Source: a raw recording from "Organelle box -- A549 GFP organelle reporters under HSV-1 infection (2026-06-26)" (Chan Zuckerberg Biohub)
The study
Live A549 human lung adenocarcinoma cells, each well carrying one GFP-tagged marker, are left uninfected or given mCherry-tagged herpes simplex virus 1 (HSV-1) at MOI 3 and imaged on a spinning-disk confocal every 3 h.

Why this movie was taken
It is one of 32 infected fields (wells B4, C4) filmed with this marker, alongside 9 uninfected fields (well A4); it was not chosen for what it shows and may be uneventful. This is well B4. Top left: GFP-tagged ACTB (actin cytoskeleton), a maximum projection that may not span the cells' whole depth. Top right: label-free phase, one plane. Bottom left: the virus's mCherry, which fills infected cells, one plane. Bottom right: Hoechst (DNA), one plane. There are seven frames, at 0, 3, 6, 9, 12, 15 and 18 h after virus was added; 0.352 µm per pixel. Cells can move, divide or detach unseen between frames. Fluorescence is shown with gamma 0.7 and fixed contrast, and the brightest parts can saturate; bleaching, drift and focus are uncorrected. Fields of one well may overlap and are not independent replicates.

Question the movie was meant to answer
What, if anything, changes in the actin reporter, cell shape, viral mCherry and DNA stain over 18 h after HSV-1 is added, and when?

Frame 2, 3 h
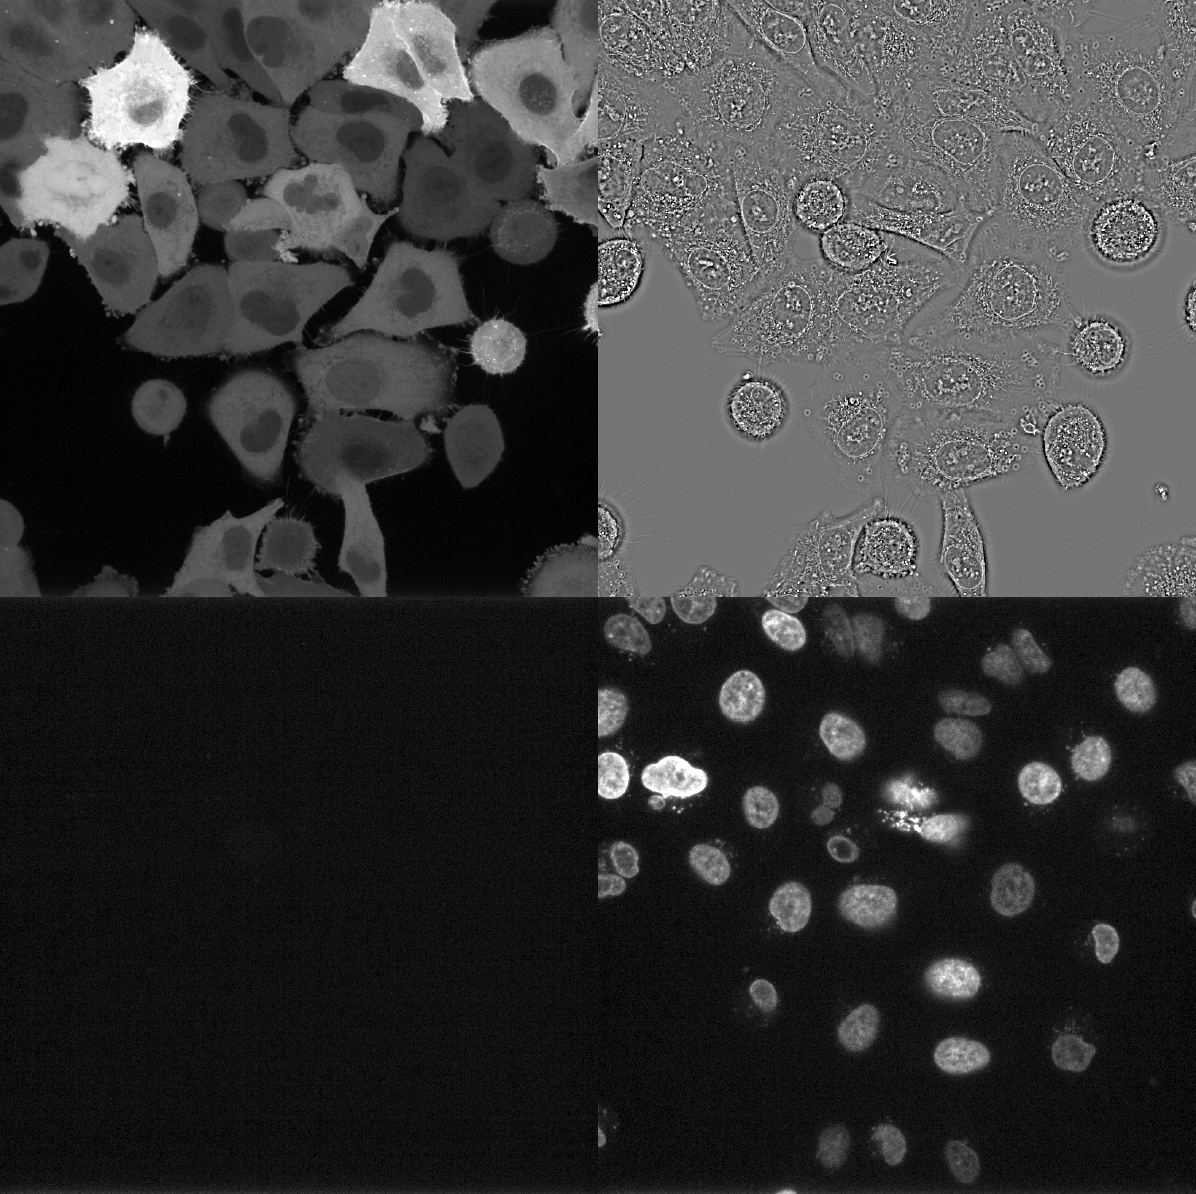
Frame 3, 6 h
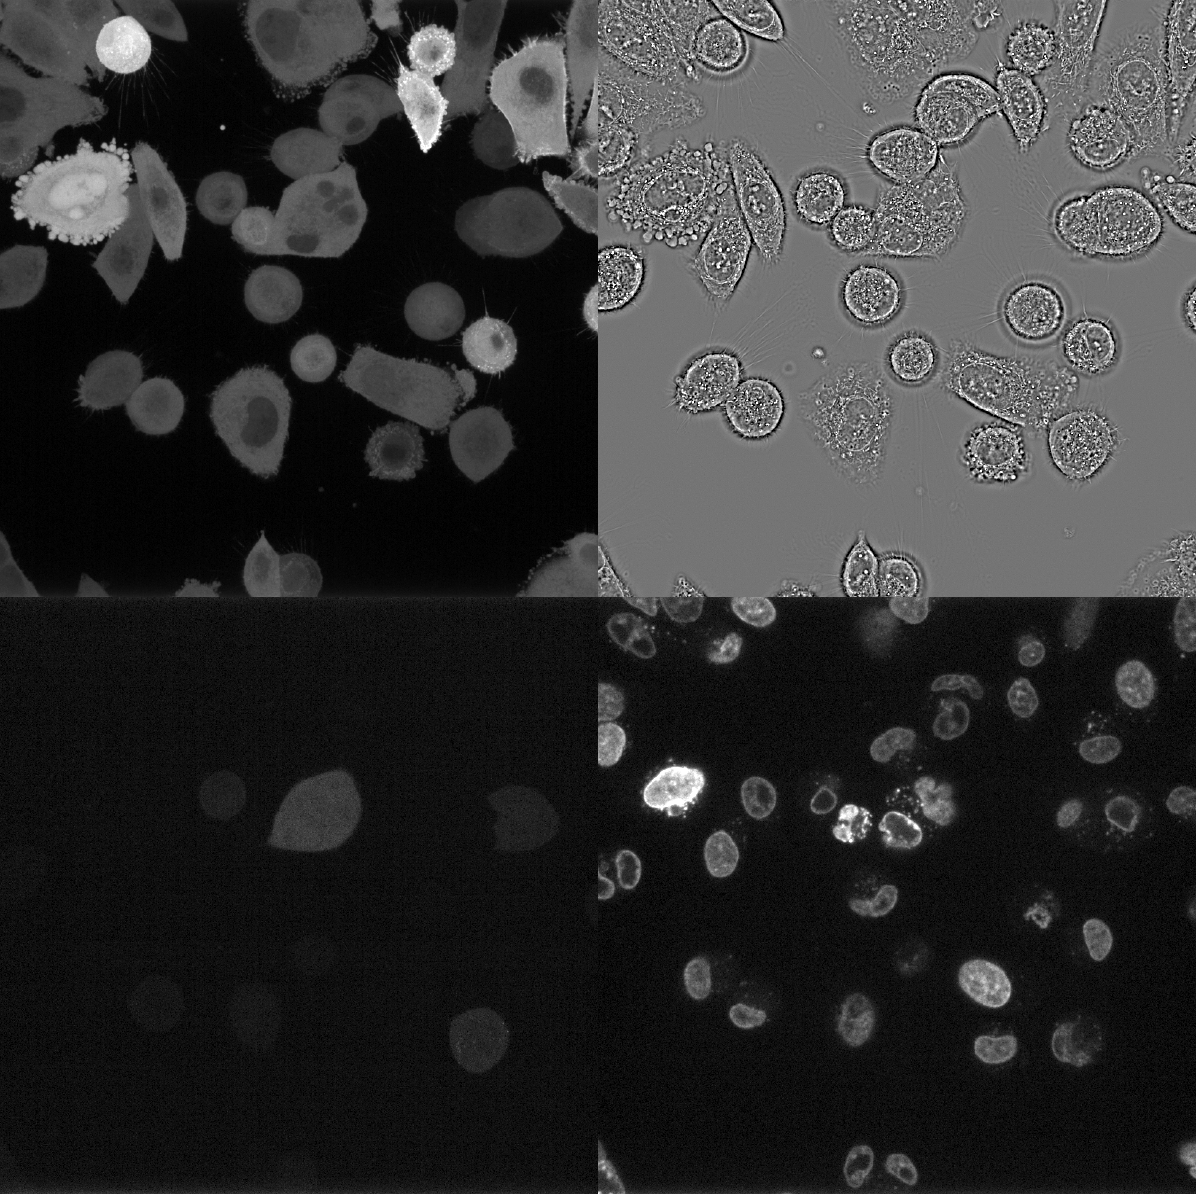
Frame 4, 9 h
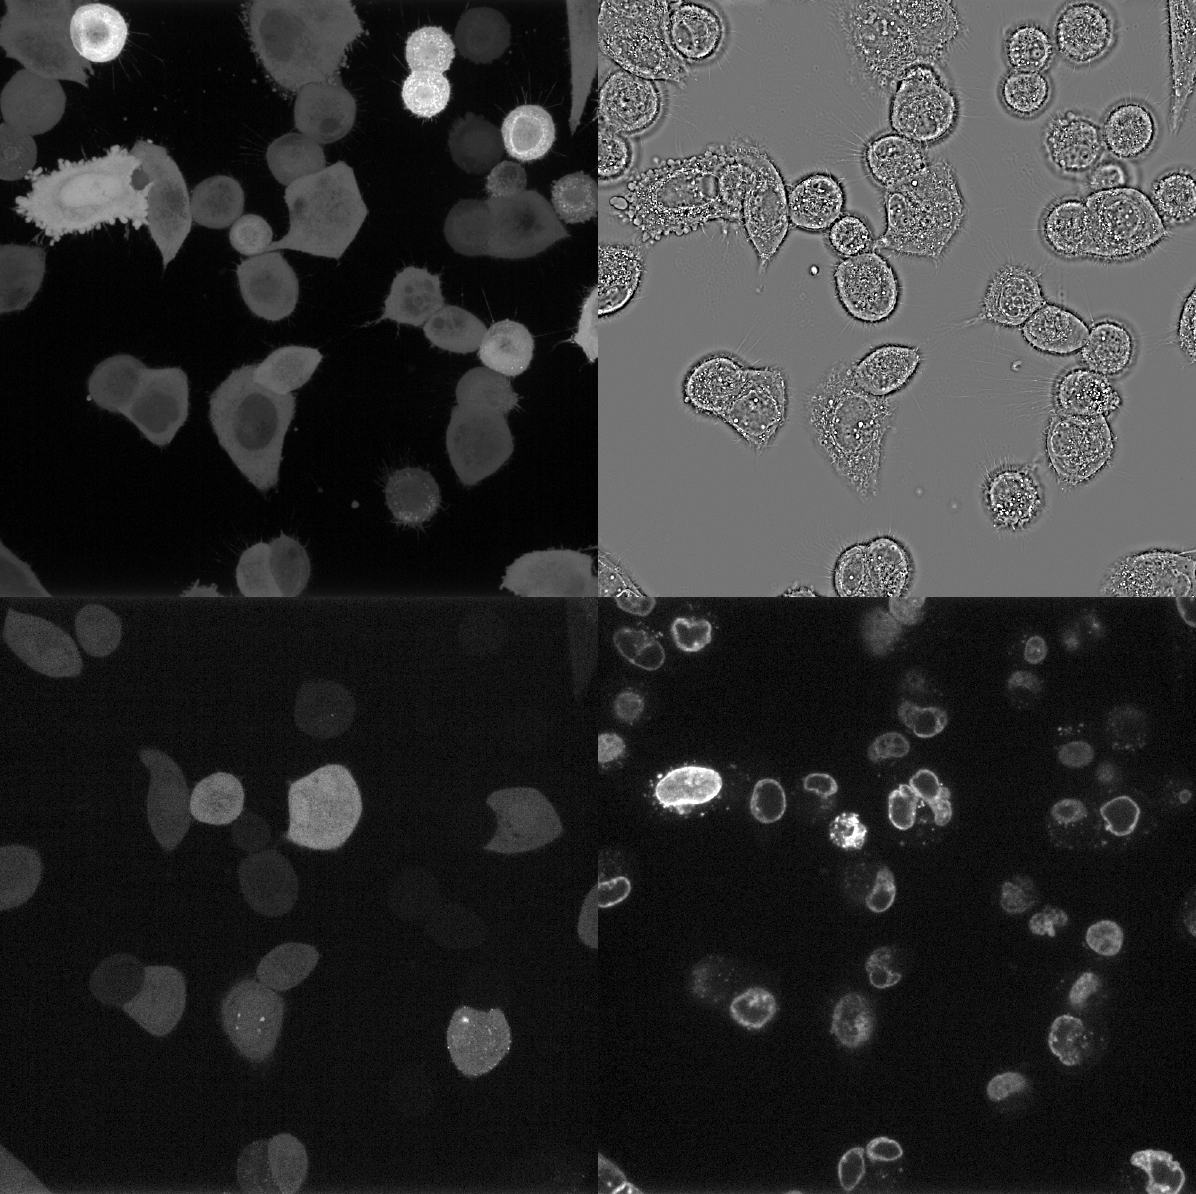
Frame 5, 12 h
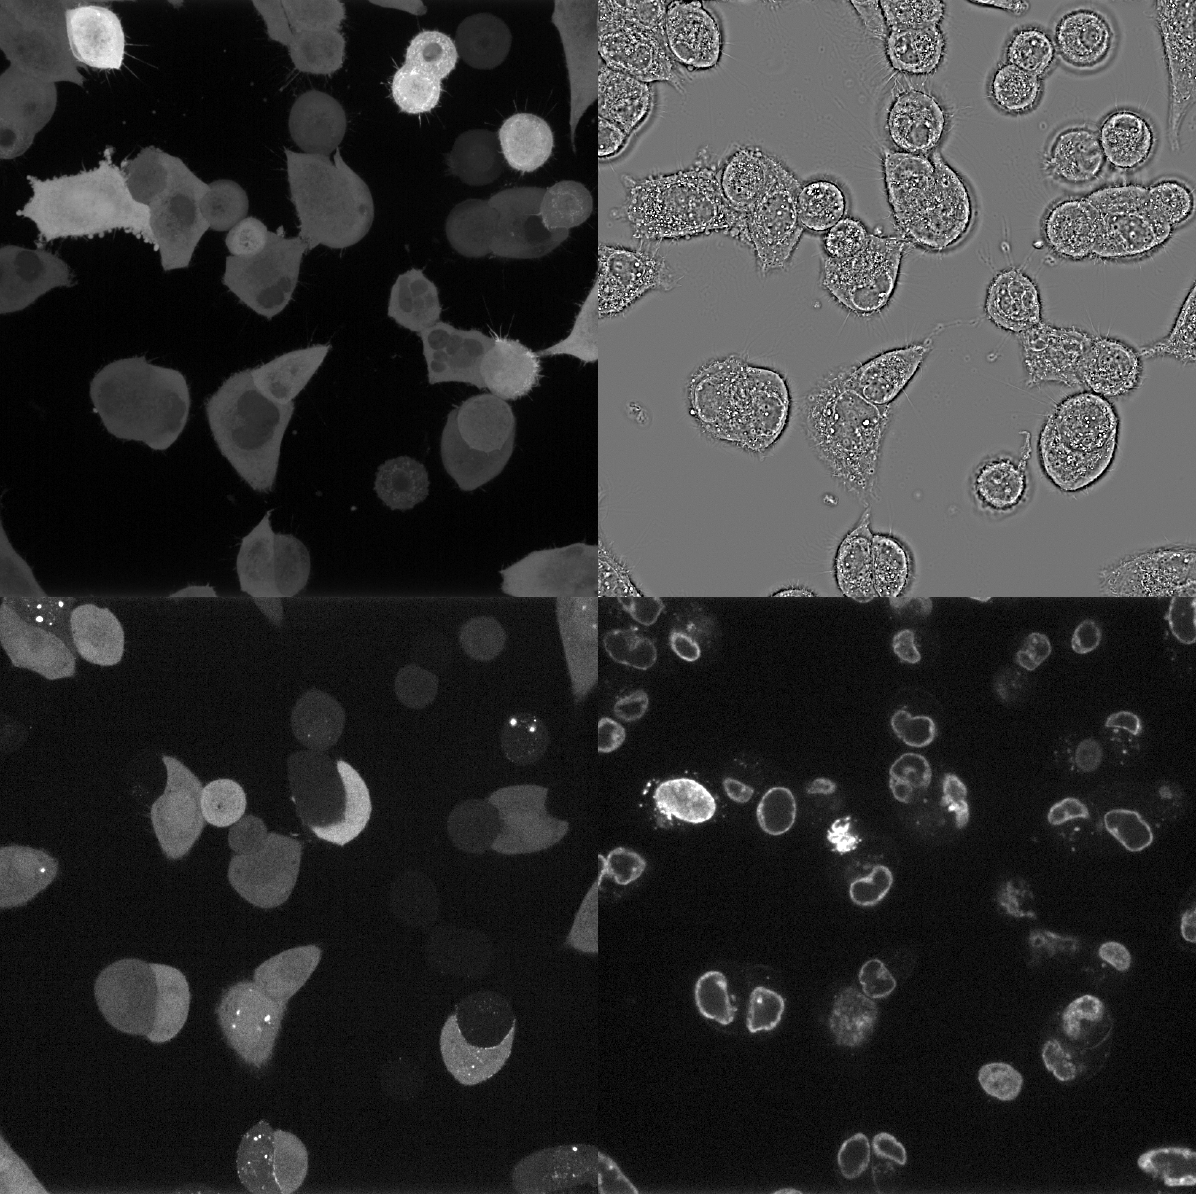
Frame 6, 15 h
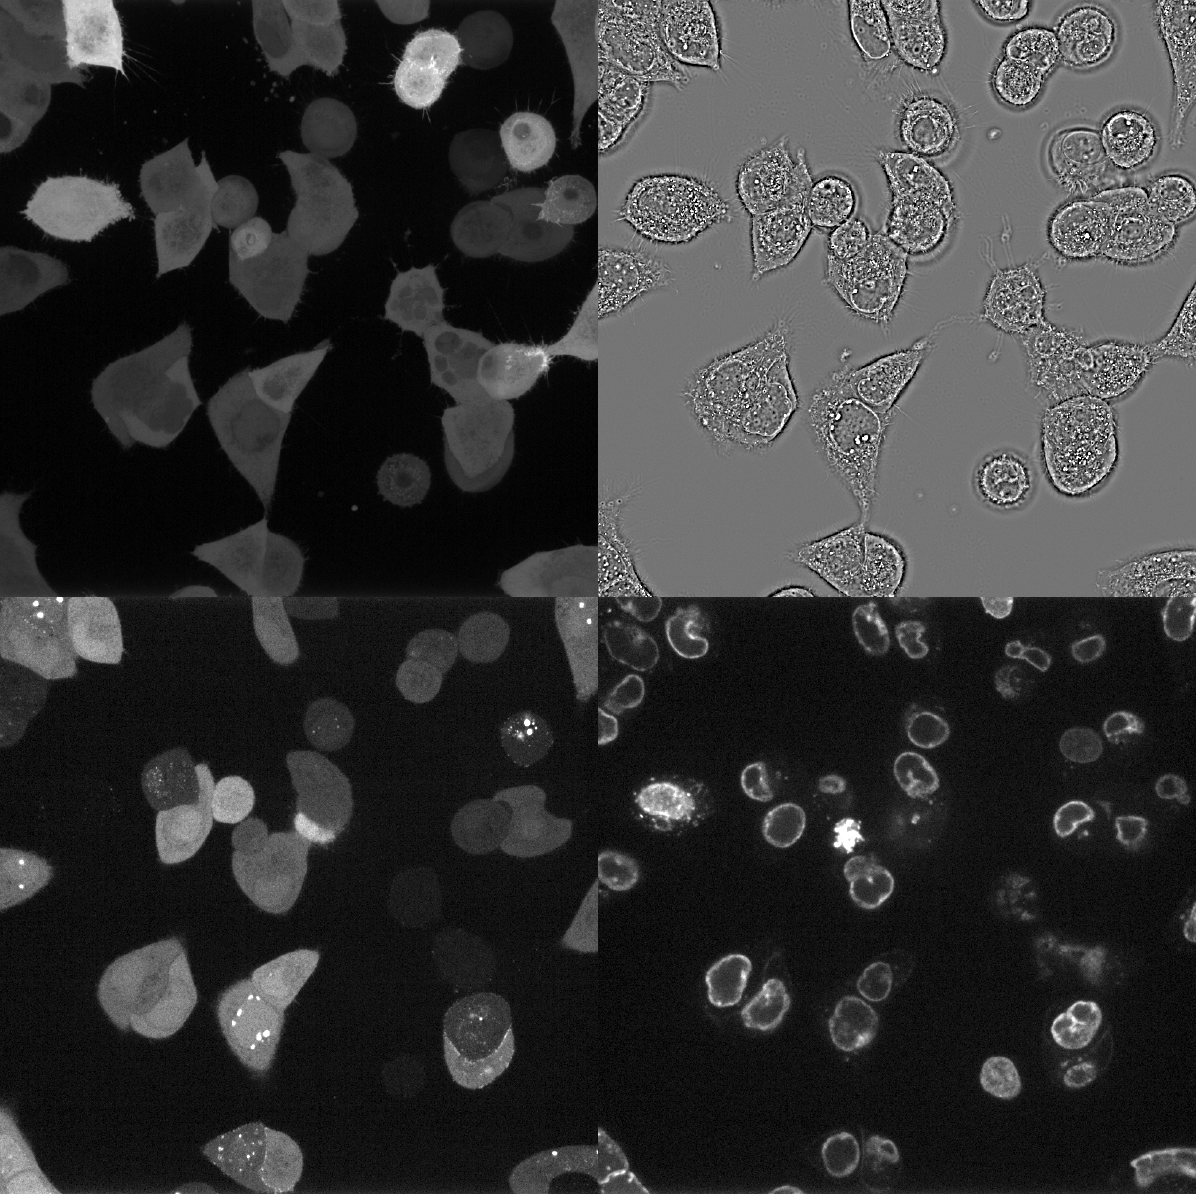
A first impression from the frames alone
One of the first cells to round never becomes clearly mCherry-positive, yet it respreads. Seen: this cell is already a spiky ball at 3 h, stays round through 9 h, flattens from 12 h, and is still near mCherry background with a filled nucleus at 18 h. A very dim round cell also rounded without clear expression. Inference: productive, reporter-positive infection is not needed for rounding or recovery. A bystander signal, incoming particles, an inoculum component or an abortive infection could cause a temporary loss of adhesion. This is sharper than rounding merely coming before expression, because here expression never clearly follows. Tracking across 3 h gaps rests on brightness and position.

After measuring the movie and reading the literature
A cell rounds and partly respreads without viral glow
In a herpes-infected well, one cell balled up within 3 hours and partly stretched out again by 15-18 hours while showing almost none of the red signal that marks infected cells, but whether that cell was infected was not tested.

What cannot be settled comes first. No viral protein was stained and no mock, UV-inactivated or entry-blocked arm exists, so the cause of rounding and this cell's infection state are untested. The full sequence was seen in 1 cell across 4 infected movies, with incomplete tracking.

Within hours of adding HSV-1 most A549 cells here pull in. A phase-contrast proxy for rounding rises from 0.29-0.39 to 0.78-0.88 of cell pixels by 6 h in 4 of 4 infected movies and falls in 2 of 2 uninfected ones. Few cells are red then. The singled-out cell is flat at 0 h, a spiky ball from 3 to 12 h, and a teardrop with an actin tuft at 18 h. Its area drops from about 960 to 285 um2 and recovers to about 500, so recovery is partial and clear only from 15 h.

Its mCherry exceeds local background by 0.2-0.9 units, against about 42 for the median nucleus in the field at 18 h. Uninfected nuclei reach at most 1.08. Yet compared with cell-free spots equally near bright cells, it is slightly high at 12 and 15 h and within range at 9 and 18 h. 'Near background' is right; 'none' is not proved. Its nucleus stays filled, without the DNA rim of most red cells.

Other cells complicate the reading. A very dim cell in the same field rounds and stays near background but does not respread. In C4_3 a cell rounds and respreads with weak but definite mCherry. In C4_9 a ball stays at background while its nucleus is brighter at the edge, as in infected neighbours, which hints that this reporter misses some infected cells.

The narrow claim survives: in 1 cell, strong reporter expression was not needed for rounding or partial recovery. The wider claim that productive infection is unnecessary remains untested. I favour abortive or very weak infection; an uninfected cell reacting to its surroundings is a serious rival, since Poisson at MOI 3 would leave about 5% of cells uninfected and only 3 of 119 segmented nuclei were within 1.5 units of background at 18 h.

GFP is a projection while mCherry and DNA are single planes, so a plane mismatch could hide red signal. The in-focus nucleus at 3-12 h argues against it; at 15 h it is poorly in plane. Three-hour gaps leave the 0-to-3 h link loosest.

No paper accompanies the record. The nearest opened paper, PMC6570482, describes abortive low-expressing cells; what is left as new is one tracked cell rounding and partly recovering. Staggered onset and viral control of adhesion are already in print.

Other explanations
1. Uninfected cell rounded by a bystander signal or inoculum component, then recovered (about 25%). For: mCherry near background, no DNA rim. At MOI 3, Poisson leaves about 5% uninfected, or about 6 of 119, so the few negatives are compatible with it. Against: reporter positivity still rose to 18 h. No mock-inoculum arm.
2. Productive infection, poor or lost reporter (about 15%). For: the C4_9 ball is at mCherry background yet its faint Hoechst is higher at the nuclear edge than centre (23 v 14 at 12 h, 19.5 v 11 at 15 h; not clear at 18 h at my chosen centre), so this reporter may miss infected-looking cells. Against: no such rim in the focal cell.
3. Tracking error (about 5%). Against: brightness, position and shape continuity.
4. Focal plane or display artefact (about 5%). Against: in-focus nucleus at 3-12 h and partly at 18 h; at 15 h it is poorly in plane.
Mitosis is unlikely: interphase-like nucleus, round for at least 9 h. GFP brightness does not predict mCherry (Spearman -0.01, 119 nuclei).

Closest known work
Nearest: PMC6570482 (opened, passages read): single-cell HSV-1 in human fibroblasts; very low expressers exposed to virus are called abortively infected. Same: reporter-low cells among positive ones. Differs: passages found do not describe rounding or respreading. Left as new: one tracked reporter-low cell that rounds and partly recovers.
PMC10374626 (opened, passages): HSV-1 cell-state maps with low-expressing abortive cells, bystander changes and morphology differences. Differs: mainly HeLa, fixed, to 12 h, no tracked recovery.
PMC5671993 (opened, passages): mCherry HSV-1 onset differs by more than 3 h among cells. Differs: no shape tracking in the passages.
PMC5676043 (opened, passages): live tracking; cell cycle, motility and density partly predict expression. Differs: roundness is an input, not an outcome.
PMC5215335 (opened, passages): pUL7-pUL51 stabilises focal adhesions and delays rounding. Differs: fixed at 8-16 h, mutant viruses, no recovery of reporter-negative cells.
PMC13431605 (abstract only): US3 drives F-actin remodelling.

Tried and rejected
Measurements against the strong reading:
- mCherry slightly above matched scatter at 12 and 15 h, not at 9 or 18 h.
- C4_9 ball: reporter-negative with an edge-bright nucleus, so reporter-negative need not mean uninfected.
- Dim round cell (402,480) becomes positive.
- No full repeat in 3 infected movies; the one respreading C4_3 cell is weakly red.
- 5% uninfected expected at MOI 3 does not exclude an uninfected cell.
- Respreading is partial and later than claimed.
Other candidates: B4_2 (230,200) blebs and elongates, reaching +1.8; the bright blebby cell at (72,200) in the main field never becomes a ball.
Artefacts checked: drift at most about 5 px; GFP does not predict mCherry at 18 h, though a weak positive relation exists in controls (rho 0.24). First area attempt merged neighbours and was replaced.

